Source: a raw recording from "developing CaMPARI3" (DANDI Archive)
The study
CaMPARI is a fluorescent calcium sensor that violet light converts permanently from green to red while calcium is high. Its fluorescence also dims reversibly on binding calcium, opposite in sign to GCaMP. The authors expressed CaMPARI1 and candidate variants in mice with viral vectors and compared them by two-photon imaging of visual cortex.

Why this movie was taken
It is one of many recordings made to compare variants. Living mouse phpV8-5 (P60) expresses CaMPARI1 variant 8 after retro-orbital injection of a PHP.N-capsid virus; visual cortex, 110 µm deep by the recording's name, 950 nm excitation. It was recorded during visual stimulation, type and timing not stored. Left: fluorescence (calcium rise = darker). Right: same area, fall below each pixel's 85th percentile in this clip, in noise units from 1 (black) to 43 (white). Clip 0-59.6 s, 150 frames 0.4 s apart, each averaging 12 raw frames (raw frames 1130-2929 of 9640), smoothed in time and space. A 172x172 px crop of a 512x512 field, chosen with the authors' traces, so not a random sample. Motion and bleaching uncorrected; movement, bleaching, stray light, vessel shadows and noise can also appear. Scale not recorded; orientation uncertain.

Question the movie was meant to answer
Does this variant's fluorescence change during visual stimulation, and if so where, when and how locally?

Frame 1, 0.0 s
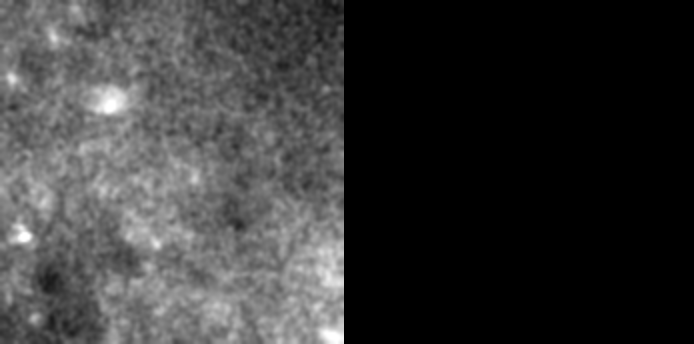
Cortical neurons here carry CaMPARI1 variant 8, in which calcium-bound calmodulin grips a peptide and strains an Eos-derived chromophore, dimming its green form. When a neuron spikes, voltage-gated channels admit calcium, and pumps, exchangers and buffers then clear it, so each burst should appear as a dip that recovers. Purified parent CaMPARI1 releases calcium at 0.29 per second (PMC6202339), a time constant of about 3.4 s; variant 8 may differ. Photoconversion needs violet light, and none is mentioned for this clip, so the reversible dimming is what is being tested. At 110 µm the plane probably lies near the layer 1 to layer 2/3 border.

Most of the signal is a diffuse haze, probably neuropil: dendrites and axons too fine to resolve, whose signal pools many cells. A few compact bright bodies stand out, the largest perhaps a strongly expressing soma; the smaller ones could be processes or sensor aggregates. The darker patches may be vessels, their shadows or weakly expressing tissue, and steady darkness alone does not mean high calcium.

The fall map is empty, but this says little about the tissue's calcium. Each site is compared with its own brighter moments in the clip, so any tissue that loses signal steadily must start blank, whether it is quiet, bleaching or drifting. The starting calcium level and the state of the stimulus are both unknown.

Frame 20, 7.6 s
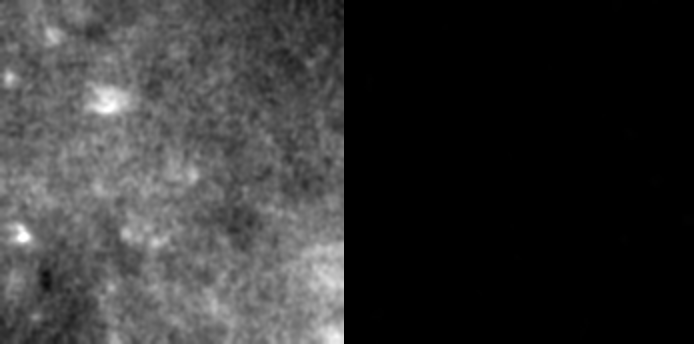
The neuropil already loses fluorescence slowly during these 7.6 s, without a burst that dips and recovers. Recorded intensity falls by about 2% to 4% in every part of the field, so this is not a steady bright state. Bleaching, slow drift or a gradual calcium rise could each cause such a shallow one-way loss, and this interval cannot separate them. The fall map stays almost empty because its reference lies below these first, brightest moments, so its blankness does not rule out a shared calcium rise. The few specks that appear late are scattered and match no cell or process, so they are probably noise. Sparse spiking is still possible: in other recordings, upper-layer cortical neurons often fire rarely, and one or two spikes may bind too little sensor to show here.

The large bright body fades only in step with the neuropil around it and stays about 45% brighter than that surround, so it shows no calcium load of its own. Its notched outline and the variable clarity of a rounded patch, possibly another soma, come and go without a lasting fall, which suits noise or slight movement through the focal plane better than calcium. The steady dark patches likewise behave like vessels, shadows or weak expression.

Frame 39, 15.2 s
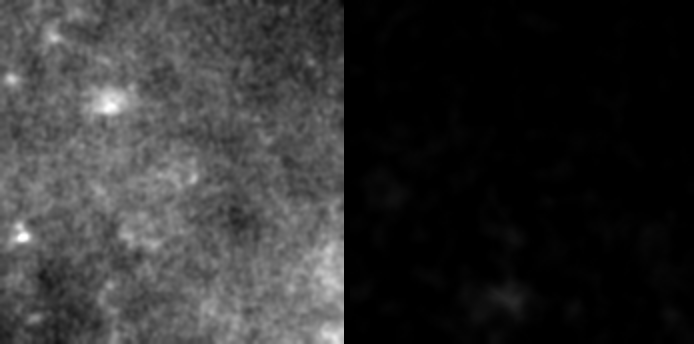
Two small territories of neuropil now fade faster than the tissue around them, the first local changes that could include calcium entry. In one, just beyond the rounded, possible soma on the side away from the large bright body, the fall map shows a faint patch from about 11.6 s that stays in place through 15.2 s. Its fluorescence is then about 14% below the start, roughly twice the loss of the field as a whole. A second territory, between the small bright pair and the large body, fades by a similar amount but shows more diffusely. Dendrites and axons there, or a cell hidden in the haze, may be firing repeatedly, so that calcium keeps sensor bound faster than it is cleared. A single burst should have begun recovering, although slow unbinding and temporal smoothing would prolong it.

The haze as a whole continues its slow loss, and the large bright body fades only in step with it. Uniform bleaching therefore explains the shared decline better than the two faster patches, but slow drift out of focus remains possible for both. Recovery in place would favour calcium, and without stimulus timing this cannot be called a visual response.

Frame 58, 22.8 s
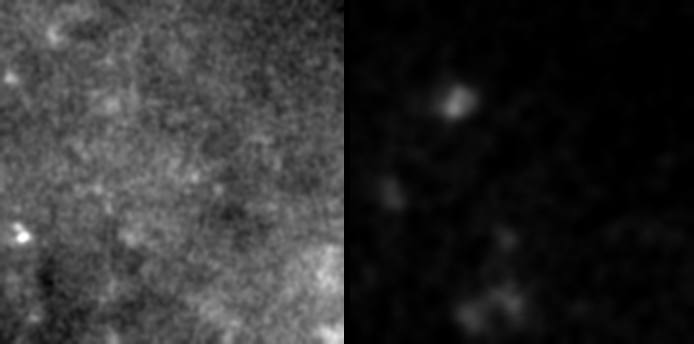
The large bright body, probably a neuron's soma, now loses most of its extra fluorescence in place, within seconds. It stays about 40% brighter than its surround until 19.2 s, falls to half that excess near 21 s, and is only about 15% brighter by 22.8 s, while a compact fall of matching size grows in the map. A large calcium load could do this, with calcium entering faster than it is cleared and binding more sensor. Loss of the sensor itself, for example through a damaged membrane, would look the same at this stage. Temporal smoothing blurs the onset slightly.

The neuropil around the body fades only slightly through these seconds, and its fine texture does not change abruptly, so a field-wide focus shift is unlikely and the event belongs to this body. The small bright pair also persists, but its core is at the top of the display range, so a modest dip in it could be hidden.

The earlier neuropil patch persists and broadens into an arch, and the patch between the pair and the body strengthens. Their slower course, without recovery, could be sustained activity or drift. The soma has not recovered either, and recovery remains the key test.

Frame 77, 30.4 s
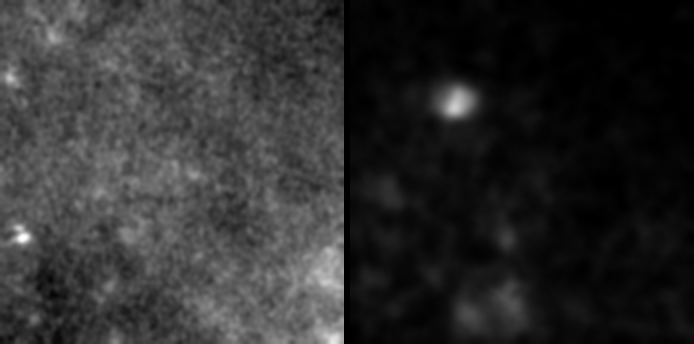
The probable soma loses all its visible excess fluorescence: it matches the surrounding neuropil by about 25 to 26 s and then stays there, while its compact fall keeps its place. Two accounts fit best. Its cytoplasm may be saturated with calcium and not clearing it, as in a failing cell. Or it may have lost its soluble sensor, for instance through a ruptured membrane. Purified CaMPARI1 has a calcium response of 5.9 (PMC6202339); if that is measured against the bound state, saturation would leave only about a seventh of the brightness, enough to sink a cell into the haze. A fall that ends at background level is also what loss of focus would produce, but the neuropil around the body keeps its texture and its position through the loss. Only a displacement confined to this body would fit, and nothing shows one.

The weaker neuropil arch nearly closes into a ring around 26 s, then becomes patchier. Until then it had faded faster than the quieter tissue far from the pair; by 30.4 s its extra loss has nearly stopped growing. It is broader than the soma's fall, so it may pool several processes or cells rather than outline one cytoplasm. The patch to one side persists faintly. No territory clearly recovers, and the rounded possible soma shows only flicker beyond the general slow loss.

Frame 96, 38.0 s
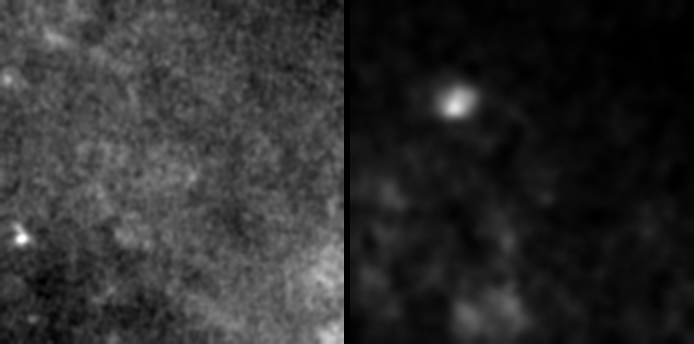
The probable soma stays invisible throughout this interval: its compact fall keeps its place, size and nearly its strength from 30.4 to 38.0 s, and its site remains indistinguishable from the neuropil. The plateau has now lasted about 12 s. Purified CaMPARI1 unbinds calcium with a time constant near 3.4 s (PMC6202339), so unless variant 8 is much slower, a finished burst should have begun to recover. Upper-layer neurons in other recordings usually fire in irregular bursts, which also fits this level hold poorly. Persistent calcium overload or loss of the sensor from the cell remain possible. Loss of the focal plane is less likely, because the tissue around the site did not shift or change texture as the body faded. Nothing here reports membrane integrity, so both remaining explanations are guesses, and calling the body a soma is still an inference.

Neuropil around the pair and the old arch shows more widespread faint falls after about 35 s, as its slow loss continues, while the arch itself persists as a blotchy patch and the side patch only flickers. By 38 s the part of the field holding the pair and arch has lost about 20% of its recorded intensity, against about 7% in the far corner beyond the large body. This slow, uneven loss suits drift or bleaching at least as well as pooled activity. The bright pair persists, and no site shows a clear recovery.

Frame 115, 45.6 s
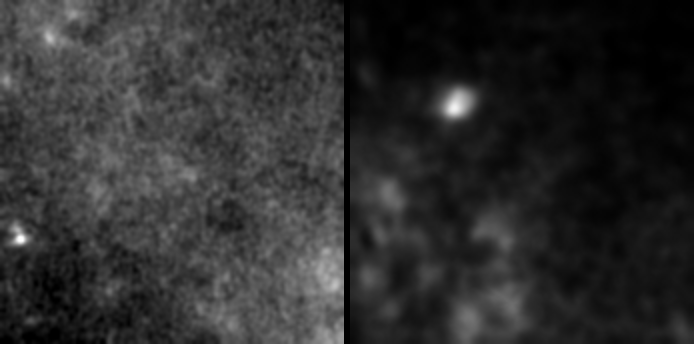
The rounded possible soma now sinks into the neuropil as the tissue begins to slide, so movement is a better-supported cause than calcium entry. The body is faintly visible at 38 s, loses about a tenth of its recorded intensity between 42 and 46 s, and blends into the haze by 45.6 s, while the fall beside and over its site strengthens. Firing could do this by loading its cytoplasm with calcium. However, tissue in several parts of the field shifts together over these seconds, by roughly a tenth of the large body's width. The bright pair moves with it, leaving a thin fall along its vacated side. A short process also appears near 39 to 40 s and then fades, as expected if different structures enter and leave the plane. This movement comes well after the large body's loss, when the tissue was nearly still, so it does not explain that event.

The patch beside the pair wavers but ends stronger, and the old neuropil patch persists. Bleaching may contribute to these gradual falls. The large body's site has now stayed at background for about 20 s without recovery, further weakening an ordinary burst as its cause.

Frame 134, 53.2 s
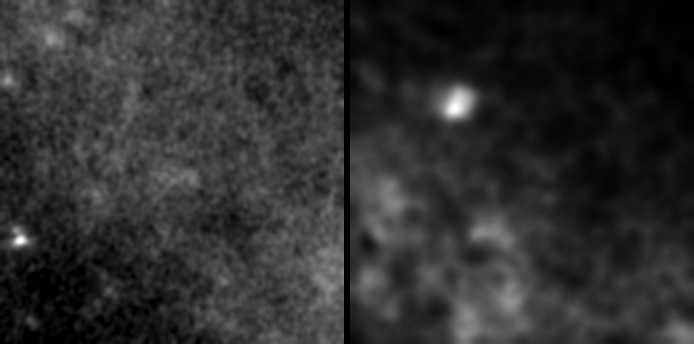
The neuropil loses signal faster and over a wider area, with no burst that rises and recovers. The slow loss steepens from about 48 s, across the half of the field holding the bright pair and the old arch, and then around the brighter neuropil at the opposite corner, where the haze visibly fades between about 50 and 53.2 s. Shared input could load many dendrites and axons with calcium together, but calcium driven by spiking would be expected to fluctuate, and this decline is mostly one-way.

Uniform bleaching fits poorly too: the part holding the pair and arch is down about 29% in recorded intensity since the start, but the far corner beyond the large body only about 10%. Uneven tissue drift is more likely, perhaps with some bleaching, and the sideways slide of the field continues through these seconds. The dark, possibly vascular territory beneath the pair seems to widen mainly because fading neuropil at its borders sinks to the bottom of the display range. The loss is not centred on it and no vessel wall is resolved, so vessel dilation has no clear support.

The pair drifts slightly further with the tissue, and the thin fall remains on its vacated side. The large body's site stays at background, now for nearly 28 s, without recovery.

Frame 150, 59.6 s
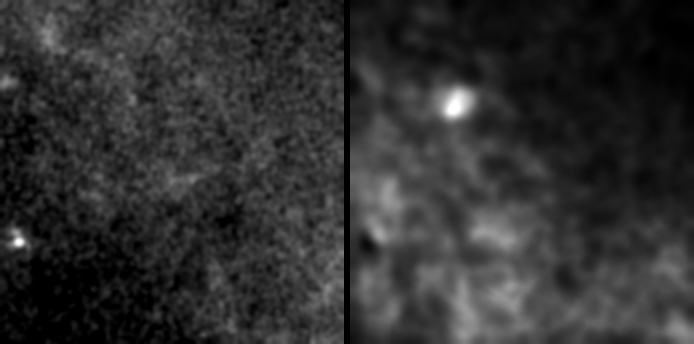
The neuropil keeps losing signal to the end, again without a burst that rises and recovers. The falls strengthen modestly and spread from the bright pair and old arch toward the large body's site, and also around the opposite corner. By 59.6 s both of these parts of the field have lost roughly 30% of their recorded intensity, but the far corner beyond the large body only about 11%. Pooled calcium in dendrites and axons could dim this sensor, but so one-way and uneven a decline better suits tissue drift, probably with some bleaching. The tissue has also slid further sideways, carrying the pair with it. The dark territory beneath the pair widens as the neuropil around it fades below the display range, so its spread is not evidence of a dilating vessel.

The large body's site still matches the surrounding neuropil, about 34 s after it levelled off. The slight late strengthening of its fall follows the haze around it. An ordinary spike burst should have recovered long before, whereas lasting calcium overload or loss of the sensor from the cell would not.

The clip shows one abrupt, local loss and a slow, spreading one, but no convincing recovering calcium transient. Without stimulus timing or recovery, it cannot establish a visual response, nor show that this variant fails to report one.

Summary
Neurons expressing CaMPARI1 variant 8 should dim when spikes admit calcium and calcium-bound calmodulin strains the chromophore, then brighten again as calcium is cleared. The haze, probably neuropil, lost fluorescence slowly from the start; the early blank map reflects its reference level, not quiet tissue. From about 10 to 12 s two small neuropil territories faded faster, one broadening into an arch and nearly a ring around 26 s before turning blotchy. Between 19.2 and 25.2 s the largest body, probably a soma, sank into the haze in place, while its surroundings kept their texture and position. It matched background from about 26 s and stayed there for 34 s. From about 40 s the whole field slid slightly, a rounded possible soma blended into the haze, and after 48 s the loss steepened. By the end, recorded intensity was down about 30% around the arch but 11% in the far corner. No site clearly dimmed and recovered. Uneven drift, probably with bleaching, best explains the slow losses but not the large body's abrupt one.

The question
The movie answers this partly: the variant's fluorescence changes, but the changes cannot be assigned to vision. The most local is the large body's loss, present at 15.2 s and gone by 30.4 s, with a compact fall that remains at 45.6 and 59.6 s. It is specific to that body, but it never recovers, although purified CaMPARI1 releases calcium with a time constant near 3.4 s (PMC6202339), so an ordinary spike burst is unlikely. The neuropil falls start faint at 15.2 s and are widespread at 59.6 s, also without recovery. Two clips of this variant in another mouse show a regular 8 s cycle of equal size in bright and dark tissue, as stray screen light would give; no clear cycle here supplies stimulus times. Local dips of 10% lasting 4 s should have shown over most of the field, but 5% dips would mostly be missed. CaMPARI1 neurons in another visual cortex study dipped by a median of about 10% at peak (PMC9871923), so this smoothed minute cannot show that the variant fails.

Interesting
1. The large body vanished within about 6 s and stayed gone. In another clip of the same mouse, at 80 µm, a ring-shaped soma also disappeared within about 4 s, in place, and did not return while its neighbours stayed. Two such events suggest that single bright cells fail, through calcium overload or by leaking sensor through a ruptured membrane. Confidence is high in the loss, low in its cause. Later raw frames, a z-stack, a calcium-insensitive red marker and a dye that enters only damaged cells would separate these.

2. The slow loss was about three times larger around the arch than in the far corner, and steepened after 48 s as the field slid. Tilted or swelling tissue leaving the focal plane could do this, with bleaching added. Confidence is moderate in movement and low in its source. Repeat with a static red marker and axial tracking.

3. Neuropil falls formed an arch, nearly a ring, around 26 s. This could be the cytoplasm of a dim soma around its nucleus, or neighbouring processes sharing input. Confidence is low, because it became blotchy and never recovered. Test with a nuclear marker and repeated trials before and after silencing spikes with tetrodotoxin.

